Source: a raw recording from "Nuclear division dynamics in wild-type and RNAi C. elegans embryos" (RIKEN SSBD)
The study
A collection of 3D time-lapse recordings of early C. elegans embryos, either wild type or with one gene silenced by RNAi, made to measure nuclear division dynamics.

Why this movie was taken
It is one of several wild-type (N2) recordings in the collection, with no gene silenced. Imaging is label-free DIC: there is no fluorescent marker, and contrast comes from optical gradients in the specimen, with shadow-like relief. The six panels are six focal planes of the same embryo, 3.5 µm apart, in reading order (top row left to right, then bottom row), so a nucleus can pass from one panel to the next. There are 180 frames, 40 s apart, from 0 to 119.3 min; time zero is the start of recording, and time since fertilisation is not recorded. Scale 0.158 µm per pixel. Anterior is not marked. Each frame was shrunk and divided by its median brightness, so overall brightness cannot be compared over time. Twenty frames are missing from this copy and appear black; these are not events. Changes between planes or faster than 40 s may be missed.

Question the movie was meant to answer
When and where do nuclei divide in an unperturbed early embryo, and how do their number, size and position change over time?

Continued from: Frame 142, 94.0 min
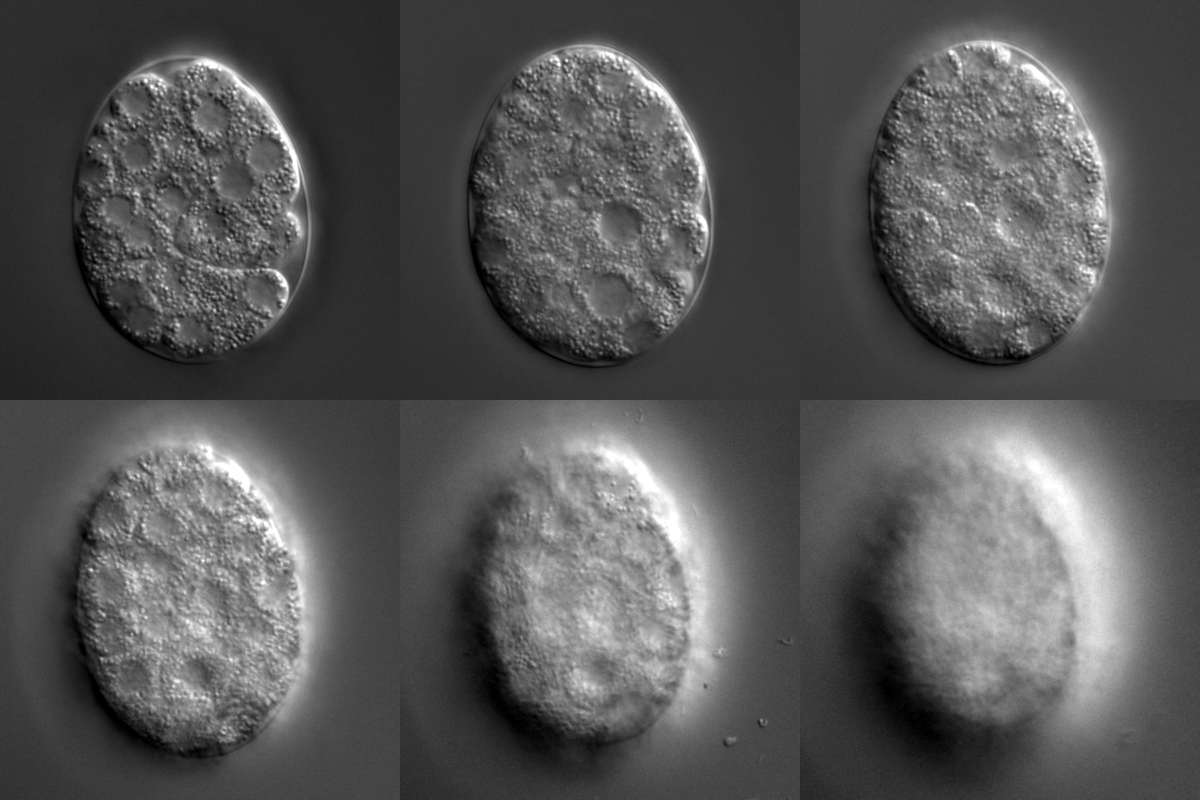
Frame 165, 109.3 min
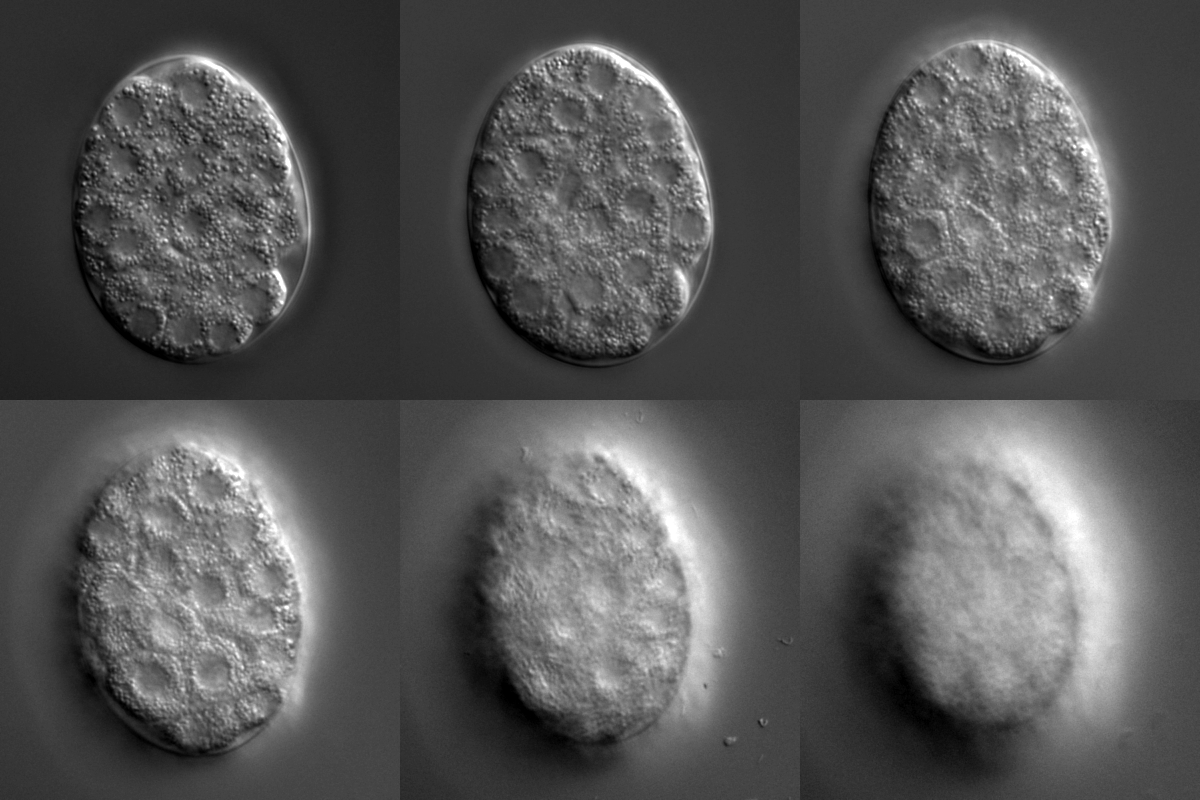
The two presumed E cells have entered mitosis and probably divided inside the embryo, the MS descendants have followed, and most AB descendants stay in interphase. By 96.6 min the more anterior E nucleus has lost its crisp outline, and the posterior one has become a large, granule-bordered clearing stretched across the long axis, consistent with envelope breakdown and spindle assembly. Neither remains as a large disc by 99.3 min, and smaller nuclei later occupy the interior, although the four daughters cannot be traced. A cycle of about 40 min since 56.7 min supports the E assignment; in other work Ea and Ep take 40–42 min, against 22–24 min for MSa and MSp (PMC4152275), and divide after ingressing.

The probable MS descendants divide next. Their large anterior-ventral nuclei are still round at 98.0 min, are stretched clearings by 100.7 min and have given way to smaller nuclei by about 103–104 min, roughly 25 min after the previous MS division.

The AB nuclei, small at 94.0 min, swell and stay bounded with no new synchronous round, so nearly 20 min after their last mitosis they have already passed the 14–17 min intervals of the earlier rounds.

The curved boundary around Ea disappears by 99.3 min, as expected once that cell rounds up and divides. In the shallowest plane the ventral hollow stays open throughout, mostly 3–4 µm deep beside the rounded posterior-ventral cell, so sealing on this side is still incomplete.

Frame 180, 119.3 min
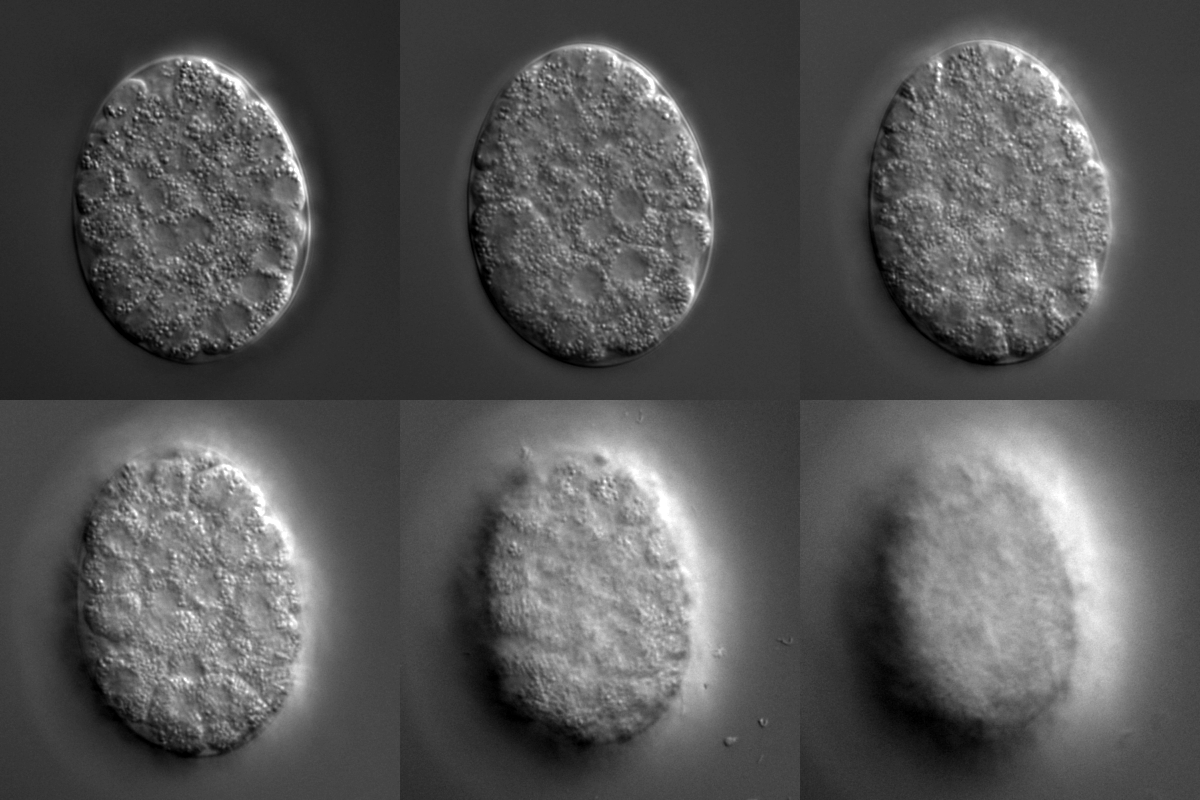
The AB descendants are passing through another broadly synchronous mitosis, and the embryo ends the recording with probably around 80 or more cells, although they cannot be counted in these planes. Their nuclei are large and bounded until about 112.6 min, then many outlines soften; between 114.6 and 119.3 min notches and clefts spread around the surface, consistent with mitotic rounding and cytokinesis. This round comes about 26 min after the last, extending the lengthening of AB cycles.

A large, deep posterior cell of uncertain lineage keeps its granule-ringed nucleus until 116.0 min; by 117.3 min it holds a clearing stretched along the long axis, probably its spindle.

Several interior nuclei toward the posterior remain crisp at 119.3 min. They could include the four E granddaughters, staying in interphase as expected of their slow cycle, but MS descendants are also possible.

The ventral hollow closes as nucleated cells line the shell there, fitting gastrulation: neighbours probably spread over ingressed cells, though division-driven crowding could contribute.

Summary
The C. elegans embryo turns one zygote into many fated cells inside a fixed eggshell by combining unequal, asynchronous divisions with cell contacts. Its paired pronuclei (0 min) lost their envelopes by 1.3 min, and the zygote split unequally into probable AB and P1 by 7.3 min. AB divided first (about 18.7–20 min), then P1 (21.3 min), giving a four-cell diamond that rearranged within the shell.

AB descendants then divided in near-synchronous rounds, at about 33, 48, 65, 90 and 115–119 min. The other lineages kept slower clocks: EMS near 37 min, P2 near 40–41 min, MS and E near 56 min, C near 60 min, P3 near 67 min, the MS daughters near 76.5 min, the C daughters near 84 min, and the E daughters only near 97 min. PAR-dependent enrichment of cell-cycle regulators in AB is known to start this timing difference. Between divisions, yolk-free nuclei rebuilt, swelled and lost their outlines again. As the MS daughters divided, presumed Ea and Ep began to move inward and were largely covered by 94 min, the start of gastrulation. The embryo ended with probably 80 or more cells.

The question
Largely, up to about 28 cells. Divisions are clear at 0–7.3 min for the zygote, 16.7–21.3 for AB and P1, 30–41.3 for four to eight cells, 46–53.3 for the next AB round, 53–60 for MS, E and C, 63–67 for the next AB round and P3, and 74–86 for the MS and C daughters. P1 divides along the long axis, AB across it.

Each nucleus starts as a small disc near the new boundary, swells, often moves toward mid-cell and blurs at mitosis. Full-grown AB nuclei measure about 9 µm across at two cells, 8–9 µm at four and eight, 6 µm at twelve to fifteen, 5 µm at about 28 and 3.5 µm after the 90 min round, while Ea and Ep still measure 5.5–6 µm at 94 min.

After about 86 min the AB rounds, the E division and an MS-descendant division near 101 min can be timed, but divisions through depth, blurred deep planes and missing frames prevent complete counts. Lineage names rest on position and timing.

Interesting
1. AB cycles lengthen abruptly. The intervals are about 14, 15 and 17 min, then about 25 and 26. In another wild-type embryo of the collection, total nuclear area peaked at about 15, 29, 43 and 59 min, then at wider spacing (about 80–86 and 107). AB cycle time is known to rise with shrinking cell volume, with a power near 0.27 (PMC4309120), which predicts only about 20% per halving; the jump from 17 to 25 min is larger, so another limit, such as replication factors or dwindling maternal CDC-25, may act. I am fairly sure of the timing but not the cause. PCNA and histone reporters would time S phase; altering ploidy or cell volume would test titration.

2. Left–right asymmetry appears during the AB-daughter divisions. By 33.3 min deep and shallow boundaries are skewed, and by 36.7 min deep nuclei lie ahead of their sisters. Chiral actomyosin flow is the probable driver (PMC4269833). I am confident of the skew. With anterior and ventral as assigned, the deep side should be left, which fits normal handedness, provided the image is not mirrored and the first plane is nearest the objective. Imaging NMY-2::GFP, with RhoA-pathway or formin CYK-1 knockdown, would test it.

3. The embryo closes its ventral surface unevenly. Ea's nucleus moves about 7 µm inward and Ep's about 5–6 µm between 72 and 94 min. The hollow beside them opens from about 77 min and closes in the deeper planes by 94 min, but in the shallowest plane, beside probable P4, it stays 3–4 µm deep until about 109 min and closes only by 117 min. The open side could be waiting for a later ingression, of MS descendants or P4, or be held open by rounded, dividing neighbours. I am confident of the E movement, less so of why one side lags. Membrane and end-1 reporters with myosin imaging, or blocked neighbour divisions, would separate these.

